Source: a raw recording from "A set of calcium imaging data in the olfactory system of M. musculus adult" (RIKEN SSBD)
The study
In vivo two-photon GCaMP imaging of the adult mouse olfactory system, from sensory neurons to mitral/tufted cells, comparing activity during nasal airflow and during odors at several dilutions.

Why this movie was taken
It is one trial of a concentration series with odor mixtures (benzaldehyde or valeraldehyde labels) and blanks. A tracheotomized mouse is filmed in the olfactory bulb; GCaMP3 is in mitral/tufted cells (dendrites in glomeruli, inferred). The odor is a mixture containing valeraldehyde, 1:8100 (read from the file label; proportions unknown). Artificial sniffing runs at one cycle per 0.6 s (inferred). Stimulus times are not recorded; odor onset is put at about 55 s from sampled trials of the series, and its end is unknown. Both panels show the same 509 x 24 µm strip. Top: fluorescence (gray). Bottom: dF/F against the mean of 48-53 s, blurred by 4 µm: black no change, red +30%, yellow +80%, white +150% or more, blue -25%, cyan -50%. There are 207 frames, 0.106 s apart, each the mean of 3 scans, covering 48.0-69.8 s of a 73 s recording. Motion and bleaching are not corrected, so drift can look like signal. No structure is labelled.

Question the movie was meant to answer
Does fluorescence in this strip change around the presumed odor time or with the sniff cycle at this dilution, and if so where and in which direction?

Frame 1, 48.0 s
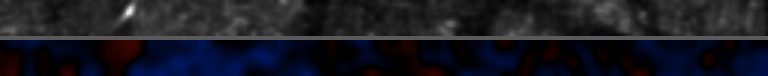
The strip probably crosses the glomerular layer of the olfactory bulb, where mitral and tufted cells spread their apical dendritic tufts. Each glomerulus collects axons from sensory neurons expressing the same odorant receptor. These axons release glutamate onto the tufts, and calcium entering the depolarised dendrites makes GCaMP3 brighter. Periglomerular and other interneurons inhibit both the axon terminals and the tufts, so an odor can also push calcium below its resting level. Because the mouse breathes through a tracheotomy, air passes through the nose only when the artificial sniff draws it, about every 0.6 s. In other work, airflow alone can drive sensory neurons, partly mechanically, so the bulb may carry a sniff rhythm before any odor arrives. The trial asks whether a dilute valeraldehyde mixture adds to, suppresses or leaves unchanged that activity.

Seven seconds before the presumed odor, the dendrites sit near their resting calcium. Resting GCaMP3 shows a dim, grainy neuropil broken by darker gaps, perhaps vessels or spaces between glomeruli, and one small bright structure, whose identity is uncertain. One broad stretch beside it lies slightly below baseline while scattered patches lie slightly above. This could be one sniff phase, spontaneous activity, noise or slight tissue movement; a single frame cannot separate them.

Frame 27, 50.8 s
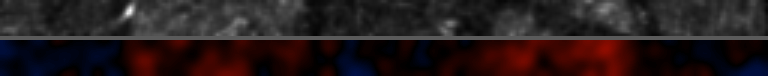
Before any odor is due, glomerulus-sized territories of mitral/tufted dendrites already cycle their calcium once every 0.6 s, which matches the inferred artificial sniff and probably reflects the sensory input that airflow drives. The broad neuropil beside the small bright structure and a second territory farther along peak together at about 48.4, 49.0, 49.6, 50.2 and 50.8 s and dip in between. The swing is about 5% either side of baseline in the broad neuropil and 8% in the second territory. The adjoining territory at the strip's end keeps different time: it is low at 48.4, highest at 49.4 as its neighbour dips, and low again at 50.3.

The end territory leads the other two by about 0.2 s, a third of a cycle. Glomeruli could differ in timing because their receptors respond differently to airflow, or because local inhibition delays some tufts. Sharp borders, opposite timing and the almost flat neuropil of the gap between the two cycling territories argue against tissue movement as the main cause. The broad dip at 48.0 s was therefore probably a low sniff phase.

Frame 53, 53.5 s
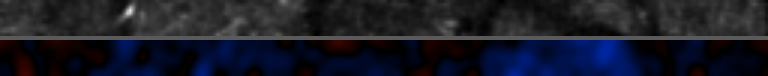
The mitral/tufted dendrites keep cycling with the sniff, with no lasting change before the presumed odor. The second territory crests at 51.4, 52.0, 52.6 and 53.2 s and sinks at 51.2, 51.7, 52.3, 53.0 and 53.5, so its rhythm is 0.6 s, one inferred sniff. It swings most, about 8% either side of baseline against 4-5% in the broad neuropil, perhaps because its sensory neurons respond more strongly to airflow.

The dips need not mean inhibition: the baseline averages whole cycles, so dendrites merely returning to rest between bursts of input would fall below it.

The end territory still peaks about 0.2 s before its neighbour, with a smaller swing of about 3%. The opposite end also carries a weak rhythm, about 2%, and it too runs ahead of the second territory. Different glomeruli thus seem to receive or pass on the same airflow at different moments of the cycle, while the gap neuropil between them shows almost no rhythm.

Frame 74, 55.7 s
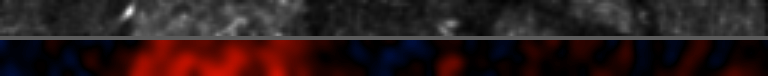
The broad neuropil beside the small bright structure begins to raise its calcium beyond its ordinary sniff swings, probably because the mixture has started to excite sensory neurons feeding this glomerulus. Its crests at 53.8, 54.4 and 55.0 s are the usual 3-4%, but the next one reaches about 11% at 55.5, the calcium does not fall back, and by 55.7 it averages about 15%, with patches near 25%. The added drive therefore appears over one sniff. The onset matches the presumed odor time, but that time is itself an estimate. In a blank trial of the series this glomerulus keeps its ordinary rhythm through these moments. The sharp border and the unmoved neighbour on the opposite side argue against drift.

The second territory shows no sustained response: its crests at 53.8, 54.4, 55.0 and 55.6 keep their usual size and 0.6 s spacing. The end territory peaks ahead of it, and at 55.5 reaches about 10%, slightly above its earlier crests, so a first odor contribution there is possible.

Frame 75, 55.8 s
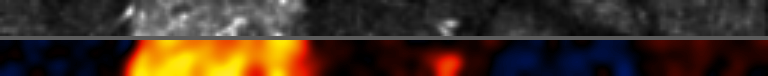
The tufts of the broad neuropil now raise their calcium steeply and together, most likely because a strong volley of odor-driven sensory input has reached this glomerulus. Calcium goes from about 15% to about 65% above baseline in a tenth of a second, with patches near 85%, far beyond any earlier swing. The smaller rise of the preceding sniff thus looks like the first weak effect of the odor, and this like the first full volley.

The whole territory rises up to a sharp border while its fine bright points brighten in place, which fits shared input to many dendrites rather than drift. A small structure in the gap beyond also rises, to about 40% at its core; it may be a cell or dendrite with related input.

The second territory falls slightly below baseline. Lateral inhibition from the active glomerulus is possible, but the dip comes at its usual sniff-phase low and is shallower than the earlier ones.

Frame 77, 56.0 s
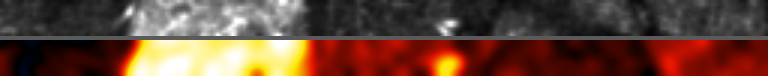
The tufts of the responding glomerulus are still accumulating calcium, reaching on average about 125% above baseline by 56.0 s, and 150% in places. They pass about 110% at 55.9, so the steep rise spans about 0.3 s. That probably combines a volley of sensory input lasting part of a sniff with GCaMP3's slow rise. The small gap structure climbs alongside, its core to about 90%, which strengthens the case for related input.

The second territory climbs from slightly below baseline to about 8% above while its active neighbour is still rising, so lateral inhibition looks less likely than a sniff trough. The end territory rises first, already up at 55.9 s and about 18% at 56.0, in keeping with its earlier sniff timing; this is twice its earlier crests, so the odor probably contributes.

The dim neuropil of the gap between the responding glomerulus and the small structure gains about 18%. Scattered light could contribute, but the opposite flank barely changes. In a blank trial the same neuropil also brightens at about this time, so its dendrites may be answering the delivery itself, such as solvent, valve or flow, as well as the odor.

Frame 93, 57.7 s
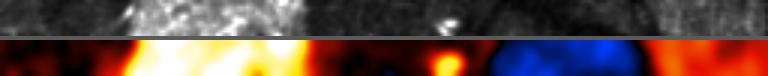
The odor now splits the glomeruli into sustained excitation and suppression, and the suppressed one is briefly excited first. In the responding glomerulus the tufts peak at about 140% near 56.6 and 57.2 s and 135% near 57.8, with dips to about 100% between, so input still arrives with each sniff before calcium can clear. The end territory climbs to about 25-45% up, making an odor contribution likely.

The second territory first crests at about 15% near 56.2 s, above every pre-odor crest, then sinks: its next crest barely reaches baseline at 56.7, and its troughs deepen to about 12% down at 57.1 and 15% by 57.7. Both crests and troughs fall, so this is not a sniff trough. Stronger odor trials of the series show the same order with a larger first rise. Delayed inhibition by interneurons is plausible, but in other work suppressed mitral/tufted calcium usually accompanied reduced glutamate input (PMC8059884), so loss of sensory drive fits at least as well.

The dim gap neuropil climbs to about 28% at 56.6, then falls to about 6%. Because its neighbour stays high, scattered light cannot explain this peak. In the blank it keeps responding sniff by sniff, so here the odor may cut its response short through inhibition or adaptation. The small gap structure stays raised.

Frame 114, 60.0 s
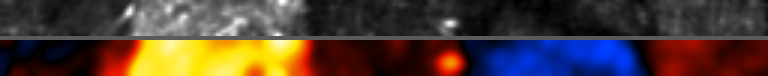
The odor response is now a maintained state with a sniff rhythm on top. The tufts of the responding glomerulus stay about 90-130% above baseline, cresting near 58.4, 59.0 and 59.5-59.7 s and lowest near 58.1, 58.6-58.8, 59.3 and 59.9. The crests recur every 0.6 s, supporting renewed sensory input with each sniff that calcium never fully clears between. They also come about 0.15-0.2 s earlier in the cycle than this glomerulus's crests before odor, as if the odor drives it at an earlier sniff phase than airflow alone.

The end territory rises and falls with it but weakens, its crests sinking from about 40% to 26%. The glomerulus's own crests sink more slightly, and the small gap structure dims to about 60% at its core. A shared decline sniff by sniff fits receptor adaptation or growing inhibition; bleaching alone is unlikely to be this uneven.

The second territory sinks slightly further, to about 15-20% down, and its sniff swing has shrunk to about a third of its pre-odor size, although the 0.6 s rhythm persists. Its dendrites have probably lost much of their effective airflow drive, but inhibition and reduced sensory input remain indistinguishable. Its suppressed edge has extended modestly toward the small gap structure.

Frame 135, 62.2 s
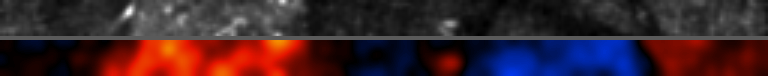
The responding glomerulus is losing its excitation, probably because odor-driven input has stopped or sharply weakened. Its tufts still crest at about 120% near 60.2 and 60.8 s and 112% near 61.4, then fall to about 63% at 61.8 and 31% at 62.2. The fall hesitates only briefly near 61.9, when the end territory and the small gap structure make a last small crest, so one weak volley may still have arrived. Calcium otherwise clears over several hundred milliseconds without another strong burst. Odor ending fits best: in the blank trial the gap neuropil's delivery-linked bursts also stop at about 61 s. The end time is not recorded, and inhibition or adaptation could contribute.

The small gap structure follows the same course, cresting with the glomerulus until 61.4 and then fading, which strengthens the case for shared input. The end territory's crests, about 20-25%, remain well below those early in the response, so its decline was more than sniff phase.

The second territory stays about 15-20% down, so its suppression does not lift as its neighbour's excitation wanes. Lingering inhibition or slow recovery of its sensory input could explain this.

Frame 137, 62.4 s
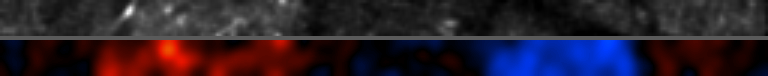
The tufts of the responding glomerulus keep clearing calcium, with no sign of a new sensory volley. They fall smoothly from about 31% to 22% and then 14% above baseline in 0.2 s, a loss of roughly a third per tenth of a second. A decay this even is what calcium extrusion and GCaMP3's slow unbinding would give once drive has largely stopped. At 60.0 s, four inferred sniffs earlier and so at a similar phase, these tufts were still near 90%, which again argues against an ordinary trough. Some fine bright points stay near 45% while the neuropil between them approaches rest, perhaps because thicker dendrites clear calcium more slowly.

The small gap structure returns to baseline and the end territory drops to about 4%, though sniff phase may contribute there. The second territory stays about 15-20% down. Its suppression thus persists as excitation nearby fades, so it probably does not depend moment by moment on that glomerulus's activity.

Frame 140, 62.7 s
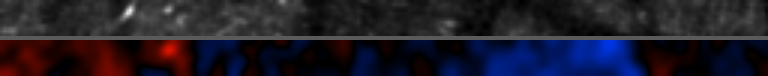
The responding glomerulus has almost finished clearing its odor-evoked calcium, while the suppressed territory passes through one sniff crest. In the glomerulus, most tufts far from the bright structure at its border reach baseline or just below by 62.6-62.7 s, while those near it keep about 10-15%. One fine bright point holds near 30%, more consistent with a slowly clearing dendrite than with fresh input to the whole glomerulus.

The second territory eases from about 20% to 12% below baseline between 62.5 and 62.7 s. That is the crest expected from its 0.6 s rhythm, a little higher than the one near 62.2, so airflow still reaches these dendrites and suppression may be starting to weaken.

The strip's opposite end and the dim neuropil leading from it to the glomerulus rise together to about 10% from 62.5 s, as their neighbour falls. That resembles the opposite end's sniff crest at 51.2 s, so airflow input with earlier timing is possible, as is rebound after odor. The end territory sinks to baseline.

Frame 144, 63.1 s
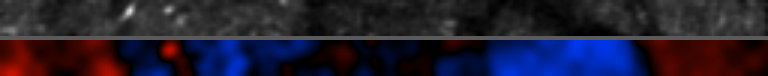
The formerly excited glomerulus now slips below its pre-odor calcium level. Its tufts average about 4-5% below by 63.1 s, with several patches 10-15% down, while one fine bright point holds near 25%. No clear sniff-like rise has interrupted the fall since about 62.0 s, nearly two inferred cycles, so even the airflow response seen before odor seems weak. The end territory nevertheless climbs from slightly below baseline at 62.8 to about 5-10% at 63.1, suggesting that airflow continues. Lingering inhibition or fatigued sensory input could therefore be quieting these tufts, though one more cycle is needed to exclude a trough.

The second territory sinks back to about 18% down by 63.0 s, the trough that follows its crest at 62.7, so it is still cycling over a depressed level.

The opposite end and the dim neuropil leading to the glomerulus stay raised, on average 5-10% and about 20% in places. Having lasted about one inferred sniff without returning to baseline, this looks like more than a single airflow crest; post-odor rebound is possible.

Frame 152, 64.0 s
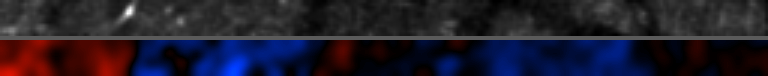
The second territory's mitral/tufted dendrites regain more of their sniff rhythm, while odor after-effects still shift different glomeruli in opposite directions. This territory crests at about 9% below baseline near 63.3 s, sinks to 17% down by 63.7 and crests at 8% down near 64.0. Successive crests, one per 0.6 s since 62.2, come steadily closer to baseline, so airflow drive is probably strengthening again as suppression weakens.

The opposite end falls to about 5% at 63.5, then returns to about 15% by 63.8-63.9, its crests also 0.6 s apart. It and the dim neuropil leading to the glomerulus are therefore probably both sniff-driven and raised above their pre-odor level.

The formerly excited glomerulus sinks slowly to about 9% down, with patches near 20%, and shows no clear sniff crest, which makes a simple trough unlikely; lingering inhibition or fatigued sensory input remains plausible. Its persistent bright point nears baseline at last, consistent with slow calcium clearance.

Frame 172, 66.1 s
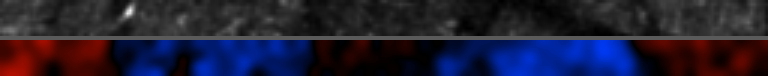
The second territory's sniff rhythm grows stronger, while the formerly excited glomerulus stays suppressed with almost none. The second territory's dendrites crest about 6% below baseline at 64.5, 65.1 and 65.8 s and sink to about 15-17% down between, including at 66.1. Airflow therefore drives them with every 0.6 s cycle from a calcium level that has only partly recovered. The end territory rises to about 7% as they sink at 66.1, in keeping with its earlier timing.

The formerly excited tufts hold about 10-13% down throughout, for several inferred sniffs, with less than 1% of sniff ripple. That fits persistent inhibition or fatigued sensory terminals. In a blank trial at the same times they fall only about 2-4% and keep a clear rhythm, so bleaching alone is unlikely. The small gap structure, which had fired with them, also sits about 5-9% down.

The opposite end stays raised by about 11% and cycles with crests near 64.3, 64.9, 65.6 and 66.2 s, again one inferred sniff apart, so its dendrites are both sniff-driven and elevated. The crest at 64.9-65.0 reaches 20%, its highest.

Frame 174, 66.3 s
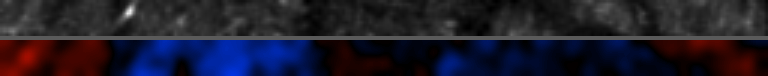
The second territory's dendrites take another fast upswing, probably as the next artificial sniff drives their sensory input. Calcium there climbs from about 16% below baseline at 66.1 s to 10% down at 66.2 and only 3% down at 66.3, with a few patches at rest. This crest comes one inferred sniff after the one at 65.8. It continues a series of crests that have come steadily nearer baseline since 62.2 s, so suppression is probably easing.

The small gap structure just beyond this territory's edge stays about 7-9% below baseline through the upswing. It fired with the excited glomerulus during the odor and now shares its depressed, almost rhythmless state, which fits dendrites or a cell tied to that glomerulus rather than to the territory beside it.

The formerly excited tufts hold about 10-12% down through the same 0.2 s, so any airflow drive reaching them is still too weak to lift their calcium. Both ends of the strip remain raised, which makes a uniform brightness change an unlikely explanation.

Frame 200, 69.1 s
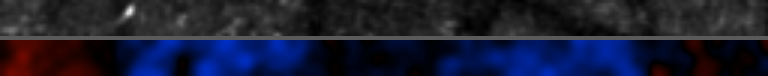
The second territory's mitral/tufted dendrites now reach above their pre-odor calcium for the first time since suppression began, so airflow drive has probably regained much of its strength. Their crests climb from about 3% below baseline at 66.3 s to 1% below at 66.9 and 67.6, then 4% above at 68.1 and 2% above at 68.7, one inferred sniff apart. Their troughs lift more slowly, from about 14% down at 66.6 and 67.3 to 11-12% at 68.5 and 69.1. Recovery therefore combines a larger sniff-evoked input with a floor that is rising but still depressed.

The small gap structure stays about 7% down even at 68.1 s and does not share this recovery.

The formerly excited tufts remain about 10-14% down, about six seconds after slipping below baseline, with only a faint 1% ripple at the sniff period. Residual inhibition or fatigued input remain possible. Slow baseline loss can explain only part of this, since in a blank trial the same tufts fall only about 4-6% below their starting level and still cycle by about 6%. The opposite end stays raised, on average about 8%, and keeps its sniff rhythm.

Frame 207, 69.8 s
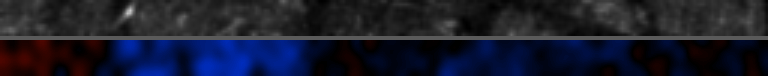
The second territory's dendrites complete one more airflow cycle. Calcium climbs from about 12% below baseline at 69.1 s to 2% above by 69.3-69.4, falls to 11% down by 69.7 and is rising again at 69.8. Trough to trough takes about 0.6 s, as in every cycle before it. A third crest above rest makes those at 68.1 and 68.7 unlikely to be chance, over a floor still slightly below its pre-odor level. The fall takes about 0.3 s, much as before odor, and landmarks barely move with the sniff, so tissue movement is an unlikely cause.

The small gap structure stays about 5-8% down, and the formerly excited glomerulus 11-14% down with barely a rhythm. The opposite end sinks from about 10% at 69.2 to 2-5% above baseline, perhaps a fading after-effect, while the end territory is back near rest.

The trial therefore ends with after-effects differing between glomeruli: airflow drive has largely returned in one, while the other has regained neither its pre-odor rhythm nor its level.

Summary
Each glomerulus pools sensory axons carrying one odorant receptor onto mitral/tufted dendrites, whose calcium GCaMP3 reports, while local interneurons inhibit both. Before odor (48-55 s), glomerulus-sized territories cycled every 0.6 s by a few percent, probably driven by artificial sniffs; the end territory led the second by a third of a cycle. From about 55.4 s one glomerulus rose, steeply at 55.8 s, to about 125% above baseline at 56.0 and 140% at 56.6. It stayed high until about 61.4 s with a crest each sniff, slowly declining. The end territory rose more weakly (up to about 45%) and declined more. A second territory was briefly excited (56.2 s), then suppressed to 15-20% below baseline, its sniff swing cut to a third. Excitation decayed between 61.4 and 62.7 s, probably because the odor ended. The excited glomerulus then slipped about 10-14% below baseline, almost without rhythm, through 69.8 s. The second territory's crests rose sniff by sniff and passed baseline from 68.1 s, over a floor still slightly low. The opposite end rose after odor, cycling with the sniff, then faded.

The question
Largely answered for this trial. Fluorescence changes near the presumed odor time, in both directions. One glomerulus is strongly excited (55.5-62 s), the end territory modestly (from about 55.9 s), and the second territory is suppressed (from about 57 s) after a brief rise. A blank trial shows none of these, although dim neuropil in the gap between the two territories brightens there too, so that part is not odor-specific. Sharp borders, opposite signs and landmarks steady to a fraction of a micrometre argue against drift. Sniff-cycle modulation at 0.6 s is clear before, during and after odor in the second and end territories, and in the excited glomerulus until its undershoot. Its link to airflow remains inferred without an airflow trace. Stimulus times are unknown, the blank's field and rhythms differ somewhat, and detector offset makes the percentages underestimates. Single trials cannot establish a dilution effect.

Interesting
The second territory is excited for about one sniff before its suppression, which outlasts the neighbor's excitation. The same order appears in the two stronger odor trials checked. Delayed lateral inhibition is possible, but in other work suppressed mitral/tufted calcium nearly always accompanied reduced glutamate input (PMC8059884). The sequence is fairly certain, the cause is not. Imaging glutamate or sensory terminals in the same glomerulus, with and without GABA-receptor blockers, could separate these.

The excited glomerulus undershoots from about 63 s with its sniff rhythm cut from about 5% to 1%, while the second territory's rhythm recovers. In the blank it keeps its rhythm and falls only a few percent, so bleaching is not the main cause. Glomerulus-specific fatigue or inhibition is likely; which one is open. Its odor-time crests also come about 0.15-0.2 s earlier in the cycle than its airflow crests. Longer recordings with airflow pauses would test both.

A small structure in the gap between the two territories rises, cycles, decays and undershoots with the excited glomerulus. It may be a cell or dendrite sharing that input; co-activity is clear, connection is a guess. Volumetric imaging or single-cell dye filling could trace it.

